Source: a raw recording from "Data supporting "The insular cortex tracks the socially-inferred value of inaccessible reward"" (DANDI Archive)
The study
Male mice learned that a cue predicts chocolate milkshake, then got the cue with the reward out of reach while three, one or no other mice could take it. Touch and pain tests followed. The authors ask how the insula represents a reward only others can reach, and whether exclusion changes responses to pain.

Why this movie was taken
It is one of many recordings collected to compare insular activity across exclusion conditions and stimuli; nobody chose it for its content. Awake wild-type C57BL/6J male Cage19-M1 (highest social rank), tested after exclusion with three mice having access. Head-mounted one-photon miniscope through a GRIN lens, anterior insular cortex; GCaMP7f brightens when neurons are active. Left: fluorescence. Right: the same field as dF/F against each pixel's 25th percentile in this clip, black -3.9%, white +45.1%. Clip 0 to 59.7 s, 200 frames about 0.3 s apart, each averaging 3 raw frames, from 9.2 min into a 22 min session. Logged: 2.0 g von Frey pressure at 14.8 s; unspecified event at 48.0 s; times approximate. No scale. Motion-corrected, 8-bit, apparently spatially filtered: dF/F is relative, dark halos may be artefacts. Bleaching uncorrected.

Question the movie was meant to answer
Does activity in the field change over the minute, where and when, and is any change related in time to the logged events?

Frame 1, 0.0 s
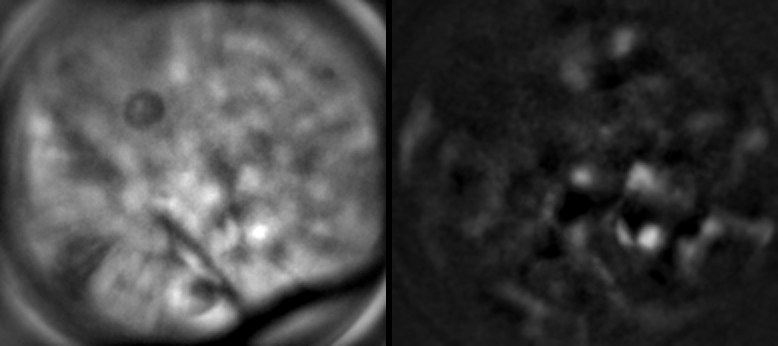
The anterior insular cortex of an awake mouse is seen through a GRIN lens, its neurons reporting activity through GCaMP7f. Spikes open voltage-gated calcium channels, calcium enters and the indicator brightens, then fades over hundreds of milliseconds or more as calcium is cleared. One-photon light also collects out-of-focus neuropil and deeper cells, so a blurred spot need not be a single neuron. The dark, unlabelled bands, a thick one along the edge of the field and a thin one joining it, are probably blood vessels.

In other work, insular neurons respond to taste, touch, pain, bodily state and social context, often as sparse, mixed ensembles. Here a high-ranking male, already excluded from a reward that three others could take, is about to receive a firm 2 g filament, which tests whether mechanical input recruits these cells.

Before that touch, the network is already active: a few compact sources near the thin vessel stand well above their own low baseline, two weaker ones are raised farther away, and most of the field is quiet. This looks like sparse ongoing activity, perhaps tied to movement or arousal, neither of which is recorded here. The black patches beside the active spots may be filtering halos or small tissue shifts, so they cannot be read as inhibition.

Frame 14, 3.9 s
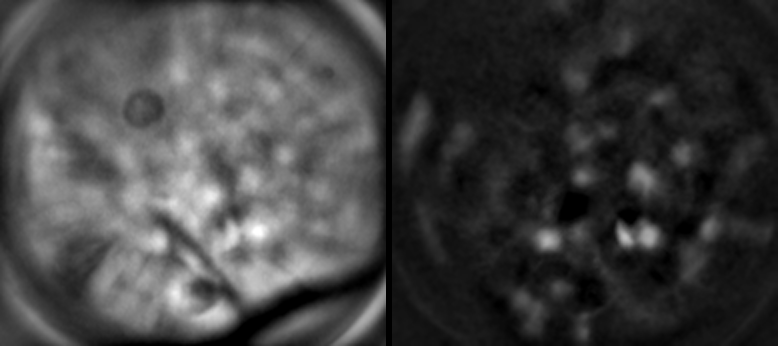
Individual insular neurons, or small clusters of them, are joining the ongoing activity one after another rather than in a single burst. A weak source beyond the thin vessel rises at about 1 to 2 s. Another beside that vessel's inner end begins near 1.8 s and climbs to become one of the strongest by 3.9 s, at about 26% dF/F, while a third, farther across the field, appears from about 2.4 s and levels off near 13%.

In other work, GCaMPs reach half their rise about 0.1 s after a single spike (PMC10060165), so the climb over two seconds beside the vessel probably reflects repeated spiking whose calcium adds up. The close pair and its larger neighbour stay raised throughout, but not in step: one member of the pair gains signal, from about 17 to 25%, while its partner and the larger neighbour each lose about a fifth. That divergence suggests separate cells with their own firing, although slow focus or tissue shifts could contribute. One of the distant early sources fades.

This turnover comes some 11 s before the logged touch, so it sets the spontaneous variability any evoked response must exceed.

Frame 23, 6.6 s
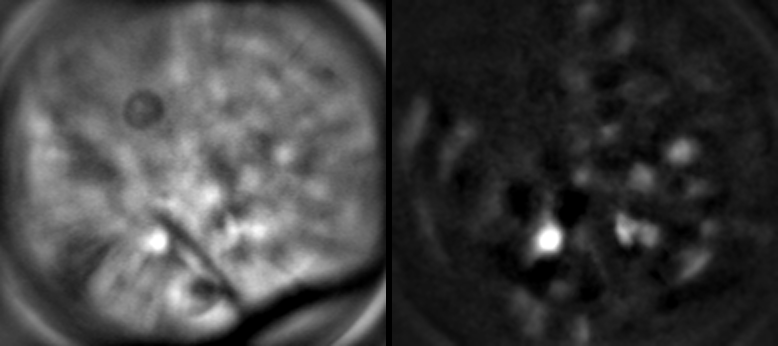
The neuron or small cluster beside the thin vessel's inner end keeps gaining calcium, while cells active earlier are quieting, so activity is changing hands rather than spreading. Its climb has now lasted about 4 s, with dF/F reaching the display ceiling around 5.7 s. That is far slower than GCaMP7f's own rise and fits sustained or accelerating firing. A faint extension on one side, clearer from 4.8 s, may be a dendrite or nearby neuropil.

The distant source that appeared from 2.4 s strengthens mainly between 4.8 and 5.7 s, then loses about a quarter by 6.6 s, a shorter bout. Meanwhile the larger neighbour and one of the close pair decline gradually, probably as firing slows and calcium is cleared. The lens rim shows faintly around 5.4 to 6.6 s, so the brain probably moved briefly, though the corrected tissue shifts too little to explain changes this large.

Of the dark patches flanking the strongest source, one has been dark since the start. The other deepens only from about 5 s, by more than the source's surrounding ring as a whole, so a filter halo probably explains part of it and a quieter spot the rest. Neither shows inhibition. All this still precedes the logged touch by 8 s.

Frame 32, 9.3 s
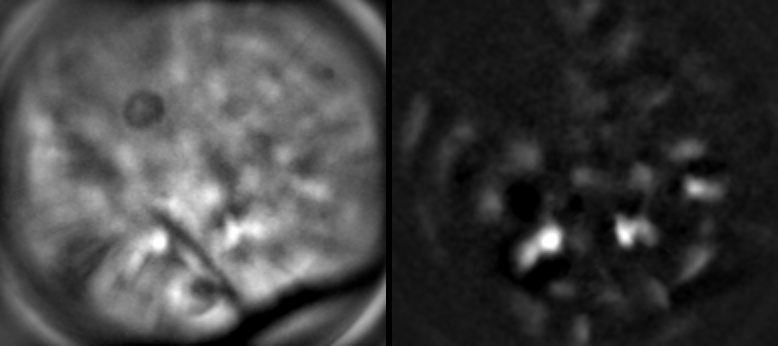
The ongoing ensemble is reorganising, with neighbouring neurons or small clusters changing in opposite directions. Across the field, a source that was barely visible at 6.6 s rises steadily to become one of the strongest by 9.3 s, at about 28% dF/F, while its neighbour, active since 2.4 s, fades from about 18 to 12% by 8.1 s and then steadies. Separate cells firing at different times would produce this, although the fading spot's flattened edge may be cut by the newcomer's halo.

Beside the thin vessel's inner end, the strong source has stopped climbing: it peaks near 7.2 s, then shrinks and dims slightly in raw fluorescence as firing probably eases, while its dF/F still exceeds the display ceiling. The extension on its outer side brightens meanwhile, from about 6 s to 9.3 s. That mismatch favours a second neuron or separate neuropil over a dendrite of the first, though a small focus shift could contribute.

One member of the close pair starts a new bout from about 7 s, climbing from 25 to 40% by 9.0 s, well above its earlier level, while its partner weakens. All this still precedes the logged touch by over 5 s.

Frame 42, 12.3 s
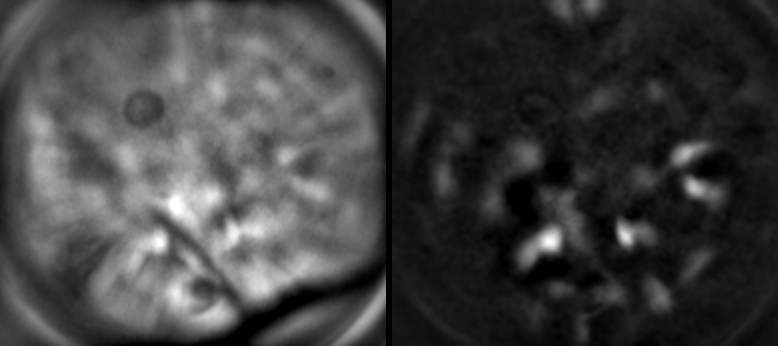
The two neighbouring sources across the field overlap in their bouts. The one that had faded climbs again from about 10.2 s, while the newer one is still gaining calcium; the newer one peaks near 11 s, at about 36% dF/F, and loses about a fifth by 12.3 s. By then the older source has reached about 26%, slightly more than its first peak at 5.7 s. So this is probably a second bout of firing, and the two cells are better read as independent than as one replacing the other.

Beside the thin vessel, the strong source loses intensity and the stronger member of the close pair also weakens, as firing probably eases. A diffuse, patchy rise builds from about 10 s on the vessel's opposite side, where the field had been dark since the start, more like neuropil or deeper, out-of-focus cells than one soma. The thin line along the vessel suggests slight displacement or a change in vessel diameter may contribute.

At 12.3 s, faint outlines around fixed dark features and the field edge suggest brain motion, but the residual jump is very small, too small for the larger changes. The touch is logged about 2.5 s later, though that timing is approximate.

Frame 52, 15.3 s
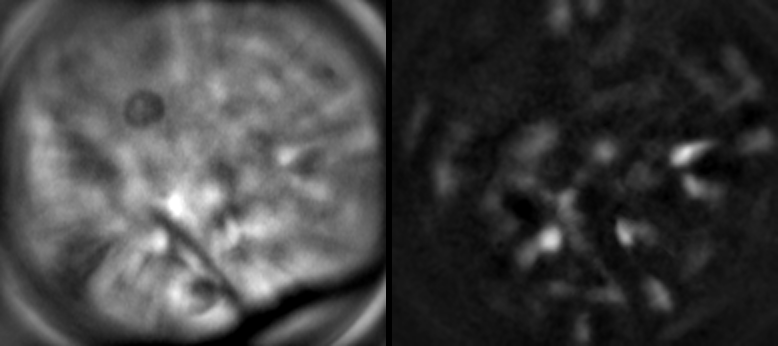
No broad burst of local sources accompanies the logged touch: the insular ensemble keeps turning over, with a few additions that mostly begin before it. A compact source toward the middle of the field, probably a neuron or small cluster, starts near 13.8 s, about a second ahead of the log, and reaches about 17% dF/F by 15.3 s. A diffuse source between it and the dark patch near the vessel rises from about 13.2 s, and one near the far edge starts near 14.1 s and is clear by 15.3 s. These starts could be ongoing activity, a reaction to the experimenter's approach, or a touch response if the log runs late. One trial cannot separate these, and only half a second has passed since the logged contact. A rise shared evenly by the whole field could not be seen either, because filtering appears to remove it.

The older of the two sources across the field peaks at about 37% near 14.7 s and begins to fall, ending a climb that started 4 s before the touch, as its partner keeps fading. Beside the thin vessel, the strong source's extension dims more than its core, again favouring separate origins. The motion outlines from 12.3 s weaken, but streaks near the far edge grow, so displacement may still contribute there.

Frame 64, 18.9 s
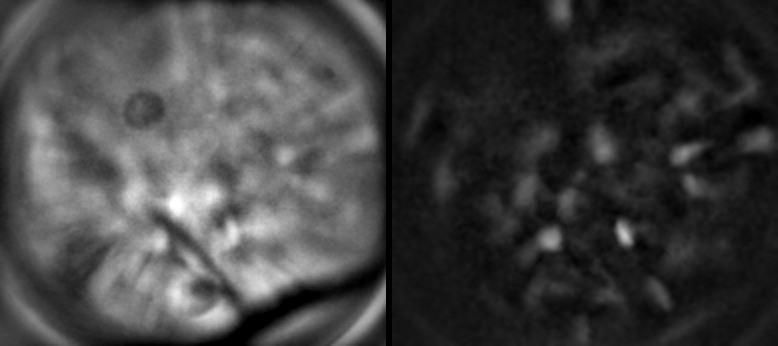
Over the four seconds after the logged touch, the insular ensemble shows only selective changes. The compact source in the middle of the field gains calcium until about 16.2 s, to about 24% dF/F, then loses nearly a third by 18.9 s. One member of the close pair starts a new bout near 15.7 s, about a second after the log, climbing from 24 to 33% by 16.8 s before easing, as its partner fades. The second is well timed for touch-evoked firing, but this cell has had bouts before, and the first source began ahead of the log, so ongoing activity explains both equally well.

Meanwhile the strong source beside the thin vessel and the pair across the field lose calcium gradually, probably as firing eases. Near that vessel source, a dark patch fills in and a diffuse source emerges there from about 16.5 to 17 s, reaching about 8% by 18.9 s: probably new activity that also starts about 2 s after the touch, though partly perhaps a receding halo.

The far-edge source noted at 15.3 s fades to about 2% and returns from about 18.3 s beside a shifting dark patch. A small tissue shift would change it by only a percent or two, so a second bout or slight refocusing is likelier.

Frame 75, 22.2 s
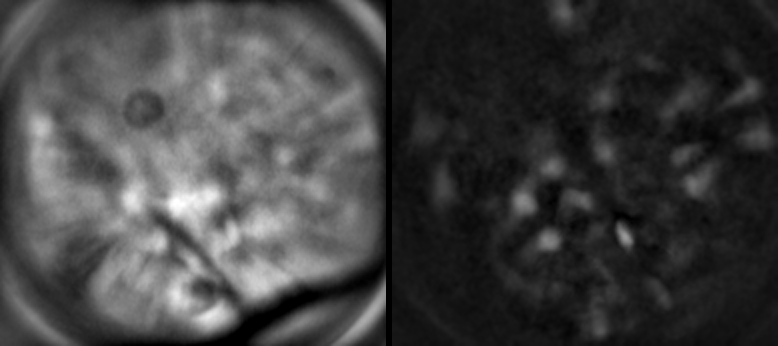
The insular ensemble shifts toward a local group of sources around the inner end of the thin vessel, while the cell or cluster in the middle of the field continues to lose calcium. Just beyond it, a new compact source appears between 19.5 and 20.1 s and stays weakly raised near 7% dF/F, probably a brief bout.

Near the vessel, the source that emerged after about 16.5 s keeps climbing steadily, from about 8 to 19%, which suggests sustained firing. Another emerges faintly beside it from about 20.1 s, and a third, more diffuse one broadens. The strong vessel source dims slightly. Their staggered gains suggest separate cells joining in turn, though overlapping halos and neuropil blur their borders. Across the field, the older neighbour fades by half while the newer one barely changes; a third source beside them switches on at about 20.4 s, so more than two cells are active there.

The climbing vessel source began about 2 s after the logged touch, while the other onsets come 5 to 7 s after it, late for a direct sensory response. Delayed behaviour or arousal could drive them, but so could the ongoing turnover. The lens rim shows again near 20.7 s, so the brain may have moved, perhaps with such behaviour.

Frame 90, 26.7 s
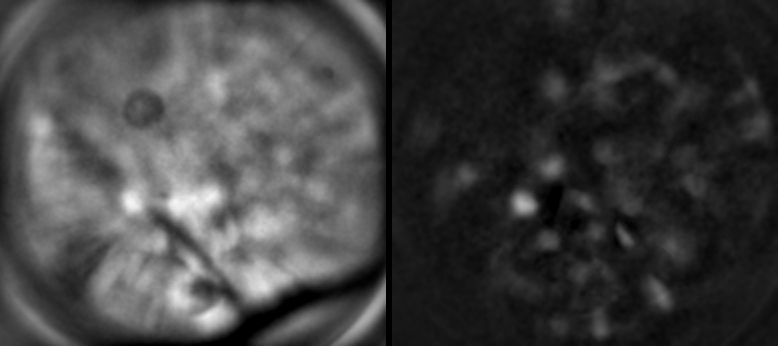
The insular ensemble concentrates on one neuron or small cluster at the inner end of the thin vessel, while most other sources quiet. The share of the field clearly above baseline falls to about 0.7% near 24.6 s, from about 3% at 12.9 s, the quietest stretch so far. The remaining strong source gains calcium steadily to about 25.8 s, a climb of some 9 s in all, which suggests sustained firing, and has eased slightly by 26.7 s. The dark patch beside it deepens as it brightens, again like a halo. Two other vessel-side sources lose calcium gradually. Across the field, the neighbouring sources now fade together, so their earlier opposite changes were probably not a fixed opposition.

New activity is scattered: a source near the junction with the thick vessel builds from about 24 s, and one close to the strong source weakens, then rebounds by 26.7 s. A faint arc farther out, clear from 25.8 s, could be neuropil or several blurred cells. Toward the near edge, raw structure shifts at 26.7 s, so the new spot there may partly reflect motion.

With onsets around 10 s or more after the logged touch, this looks more like ongoing turnover than a direct touch response.

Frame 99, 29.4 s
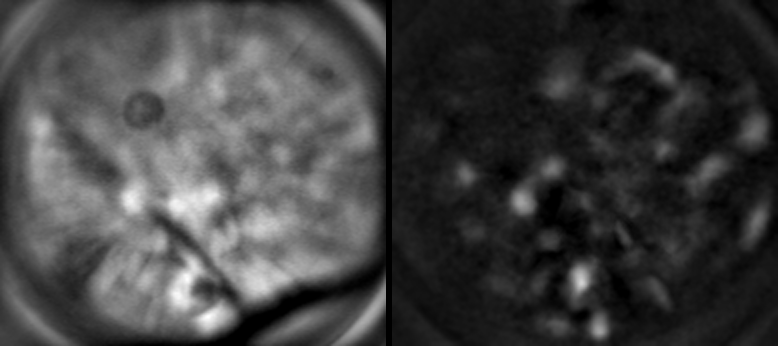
The insular ensemble moves its activity away from the inner end of the thin vessel and toward the thick vessel. A neuron or small cluster beside the thin vessel's outer stretch, barely raised at 27.0 s, gains calcium quickly by 27.6 s and keeps brightening to 29.4 s, as expected if a burst leads into continued firing. The near-edge spot I suspected of motion at 26.7 s persists and strengthens, which makes real activity more likely, although this pair lies among sharp raw contrasts where small shifts matter. The previously dominant source dims, probably as firing eases, while the elongated one beside the thick vessel fades.

Along the far edge, one source builds from 27.0 s and a streak from about 28.2 s. By 29.4 s, two more spots appear nearby as the arc sharpens, the strong source changes shape and the lens rim becomes visible, so brain motion or refocusing probably contributes to these last changes. The turnover continues without a logged event nearby.

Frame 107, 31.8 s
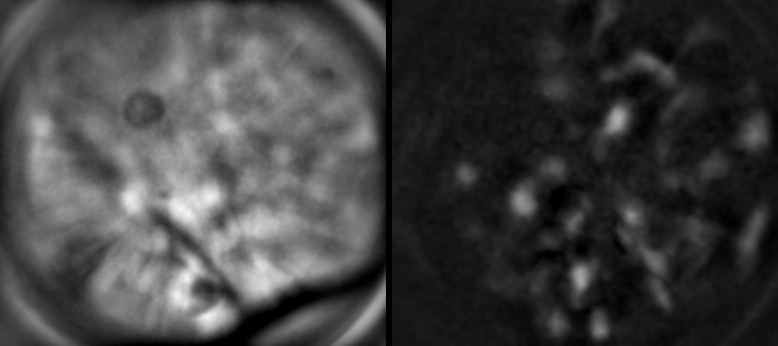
A neuron or small cluster between the middle of the field and the far-edge arc becomes newly active. It emerges by about 30 s and gains calcium steadily to about 26% dF/F at 31.8 s, so repeated spiking probably accumulates calcium faster than the cell clears it. A fainter tail on its inner side could be neuropil, a process or a second cell.

Farther toward the side of the field, an elongated source loses nearly half its signal over the same period, while the source beside the thin vessel's outer stretch stops climbing near 29.7 s and loses about a quarter.

Between the thin vessel and the field's side, a compact source and an elongated one switch on together from about 30.6 s, each gaining roughly 13 to 16 points of dF/F by 31.8 s. They flank a narrow bright-dark streak, and new streaks appear at the far edge by 31.5 to 31.8 s, but the tissue stays too steady for displacement to explain gains this large, so shared or coincident firing is likelier. These onsets, about 15 s after the logged touch, again fit ongoing turnover better than a direct response.

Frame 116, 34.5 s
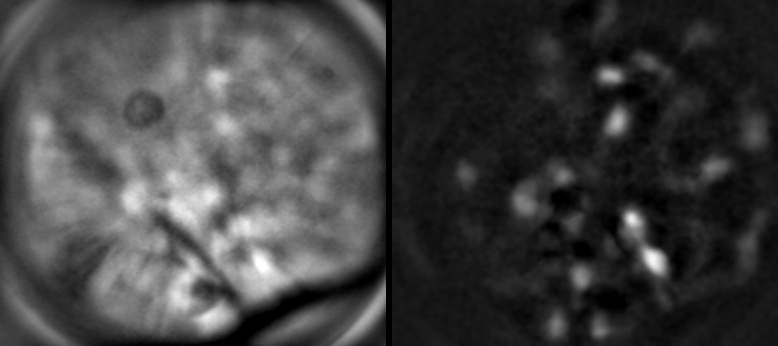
Two neighbouring neurons or small clusters between the thin vessel and the field's side now dominate the ensemble, gaining calcium together for over 2 s, probably through sustained firing. The inner one peaks near 33.9 s, at about 37% dF/F, and then eases, while its partner climbs to about 40% at 34.5 s, so they are probably separate cells, perhaps sharing an input.

Near the far edge, one end of the arc condenses into a compact source from about 32 s, reaching about 25% by 34.5 s, while the rest fades. That favours several distinct sources over one continuous structure. Toward the field's side, the elongated source that had been fading rises again from about 33 s with a faint tail, possibly a process or neuropil.

Meanwhile the mid-field source peaks near 32.7 to 33 s and eases, and the source at the thin vessel's inner end keeps dimming. No logged event is near, so the turnover looks spontaneous or driven by unrecorded behaviour.

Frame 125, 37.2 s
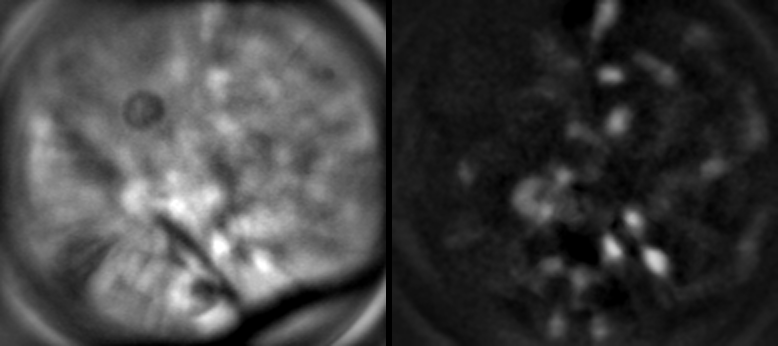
A third neuron or small cluster joins the active pair, on the side facing the thin vessel. It is faint at 34.8 s, distinct by 35.4 s and still gaining calcium at 37.2 s, near 30% dF/F, so firing is probably sustained over about 2 s. The pair meanwhile loses calcium slowly, the inner member by about a fifth and its partner by slightly less, which makes a separate cell joining likelier than one shared drive. Losses this slow outlast the indicator: in other work GCaMP7f fell by half in about 0.3 s after a stimulus (PMC10060165), so the pair is probably tapering its firing or clearing calcium slowly. The dark patch that deepens beside the newcomer lies over the vessel, so a halo, slight displacement or vessel widening could explain it, rather than inhibition.

At the vessel's inner end, a source broadens into a diffuse glow, probably several blurred cells or neuropil. The mid-field source keeps fading, while a faint new spot appears near it from about 35.7 s. The far-edge streak grows beside a dark patch, mainly between 34.5 and 36.3 s; a halo, a small local shift or activity there could each produce that pairing. Over 20 s after the touch, this remains local turnover.

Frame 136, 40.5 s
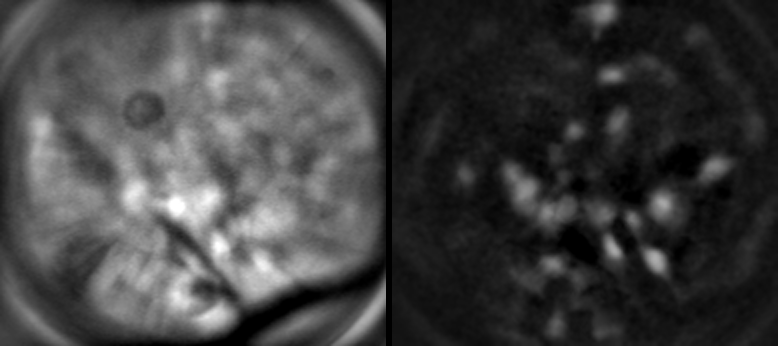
The insular ensemble spreads its activity among several neighbours as the previously dominant trio quiets. The share of the field clearly above baseline reaches about 3.3% near 39 s, the broadest so far, although no single source dominates. A neuron or small cluster just beyond the trio, away from the thin vessel, emerges by about 37.5 s and gains calcium steadily to about 24% dF/F at 40.5 s, which fits 3 s or more of repeated spiking. The trio's inner member loses nearly half its signal meanwhile, the vessel-facing one dims after about 38 s and the third declines least, again favouring separate cells.

At the vessel's inner end, the diffuse glow resolves into distinct lobes from 38.4 s, one coinciding with a sharper bright spot in raw fluorescence. This supports several cells over uniform neuropil, though a slight focus change could also sharpen them.

Toward the field's side, a fading source rebounds quickly between 38.1 and 39.3 s, from about 10 to 23%, beside a growing dark patch that is probably a halo around a new bout. The next logged event is still over 7 s away.

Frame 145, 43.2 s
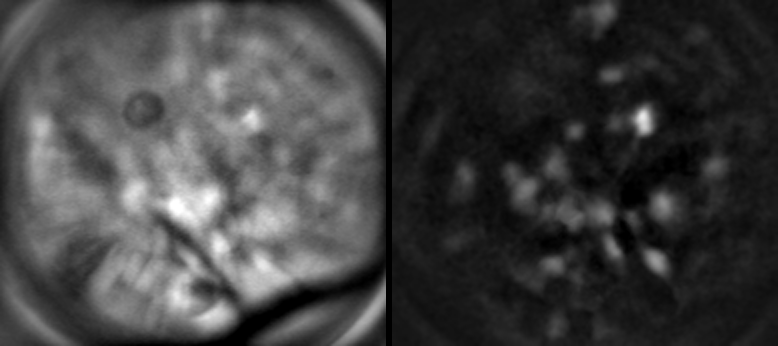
A neuron beyond the middle of the field, or a tight cluster, starts a new bout and becomes the strongest source. It is absent at 40.8 s, distinct by 41.4 s and still gaining calcium at 43.2 s, brightening clearly in raw fluorescence, so it has probably fired repeatedly for about 2 s. From about 42.6 s a thin line reaches from it toward the thin vessel, clearest at 43.2 s. This is probably a dendrite filling with calcium, which would favour a single neuron, although a filtering or motion streak is possible.

The weaker source beside it dims steadily as the newcomer rises, probably another cell going quiet, with the newcomer's halo perhaps adding to the loss. The source toward the field's side loses most of its signal, while the one just beyond the trio holds until about 41.4 s and then eases. At the vessel's inner end, the sharp raw spot fades by 42.0 s, and a diffuse source emerges farther inward.

These staggered changes precede the 48.0 s event by about 5 s, again fitting ongoing turnover.

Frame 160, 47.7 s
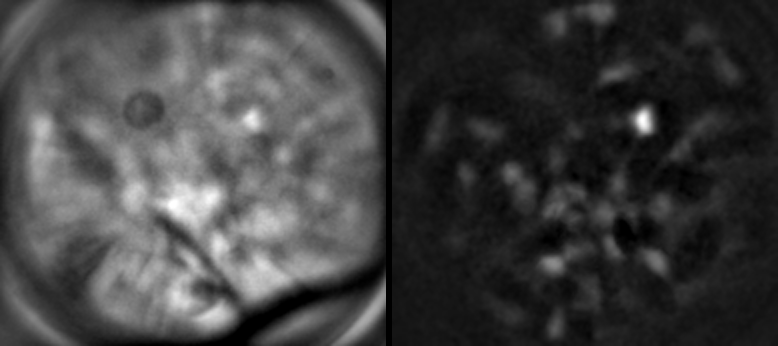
The brightest neuron, or tight cluster, beyond the middle of the field pauses and then fires a second bout. It loses about a quarter of its dF/F by 44.4 s, rises quickly to about 42% by 45.6 s and near the display ceiling by 46.2 s, and eases by 47.7 s. The thin line toward the vessel fades with the first dip and returns with the second rise, clearest near 46 s, though at only 2 to 3% dF/F. That tracking strengthens the dendrite reading, although a spot near its inner end at 47.7 s could be another cell.

The source just beyond the trio loses half its signal, while one across the thin vessel gains calcium between 44.4 and 45.6 s and stays raised.

From about 44.4 to 46 s, elongated spots rise around the periphery, nearly together with that second bout. The lens rim stays still, and a shift fits only one of these spots well, so shared activity, perhaps with arousal or movement, now seems at least as likely as displacement. From about 47 s, two sources near the thin vessel also begin to climb, one at its inner end and one beside its outer stretch. All of these start before the approximate 48.0 s log.

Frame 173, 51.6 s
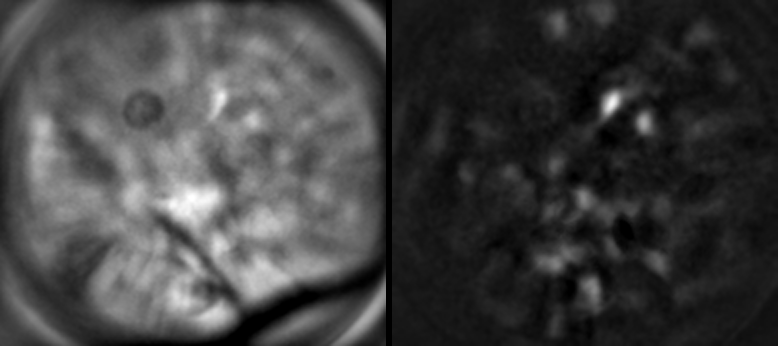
Another neuron or tight cluster beyond the middle of the field takes over as the strongest source, while the previous leader winds down. The newcomer is barely visible at 49.8 s, distinct by 50.4 s and still gaining calcium at 51.6 s, near 35% dF/F, so repeated firing is likely. From about 51.0 s its tapered end runs into a faint line toward the thin vessel's inner end, probably a dendrite. The spot at that line's end was faintly raised earlier, so it may be a separate cell. The former leader loses over a third in about 4 s, slower than indicator decay alone, suggesting reduced firing or slow calcium clearance rather than an abrupt stop.

A source beside the thin vessel's outer stretch climbs smoothly to about 26% by 49.2 s. It lies closest in time to the 48.0 s event, but it was already rising from about 47.4 s and does not change pace at the log. Its gain is too large for the small tissue shifts present, so real activity is likely. A source at the vessel's inner end likewise started before the log and keeps rising. Several peripheral spots and streaks fade by 51.6 s, as after a passing arousal-related rise. No burst of new sources follows the event.

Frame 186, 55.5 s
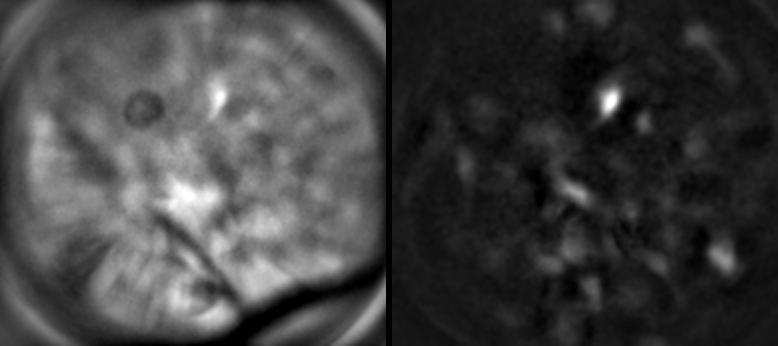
The neuron that took over beyond the middle of the field sustains its bout, reaching the dF/F ceiling by about 52.8 s and easing only slightly by 55.5 s. Its line toward the thin vessel is clearest at 52.8 s and shortens by 54.3 s, while a fainter extension on the opposite side also fades. Thin dendrites often clear calcium faster than the soma, which could explain the mismatch, although a deepening halo or focus shift could hide them. The former leader keeps dimming, to about a quarter of its peak.

At the vessel's inner end, an elongated source strengthens further from 52.2 to 54.6 s, then holds. It may be one neuron with a process or several cells, and uneven raw contrast leaves displacement possible. Near the thick vessel, toward the field's side, another source emerges faintly at 52.8 s and climbs to 55.5 s, probably through repeated firing. Across the field, where the early neighbours had fired, a brief weak bout peaks near 54.6 s, in one of those cells or one beside it.

These onsets, about 5 s or more after the unspecified event, fit continued turnover better than a direct response.

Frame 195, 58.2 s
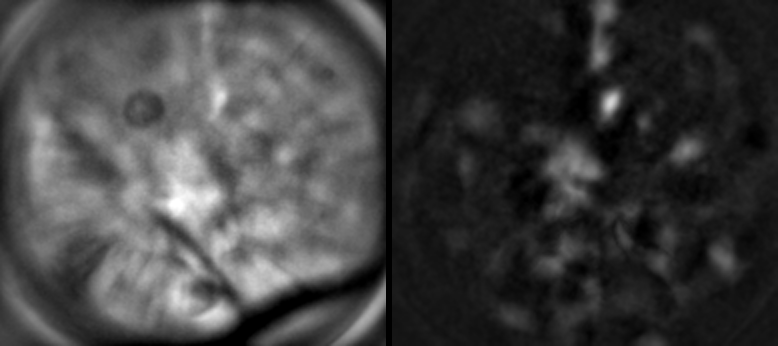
The anterior insula adds a broad, diffuse rise just inward of the thin vessel's inner end, unlike the compact bouts that dominated before. It starts near 55.5 s, is faint to 56.4 s and reaches about 21% dF/F by 58.2 s. Its blurred, patchy shape suggests neuropil or deeper neurons firing together. The elongated source beside it loses over a third of its signal meanwhile, so the two are probably separate, although a focus shift could trade sharp signal for blur.

Across the field, one of the two neighbours that fired by turns early in the clip becomes active again: it rises from about 56 s and strengthens to about 17% by 58.2 s. A faint tail at 57.3 s may be a process. Its return after some 40 s suggests that the same cells can be recruited repeatedly, not only new ones. The leading neuron slowly loses calcium, as does the source near the thick vessel. From about 57 s a streak grows inward from the far edge as the leader dims, so it is unlikely to be simply that neuron's dendrite; other cells or displacement could produce it.

These onsets, 8 to 9 s after the unspecified event, again favour ongoing turnover, perhaps with a shift in arousal or movement.

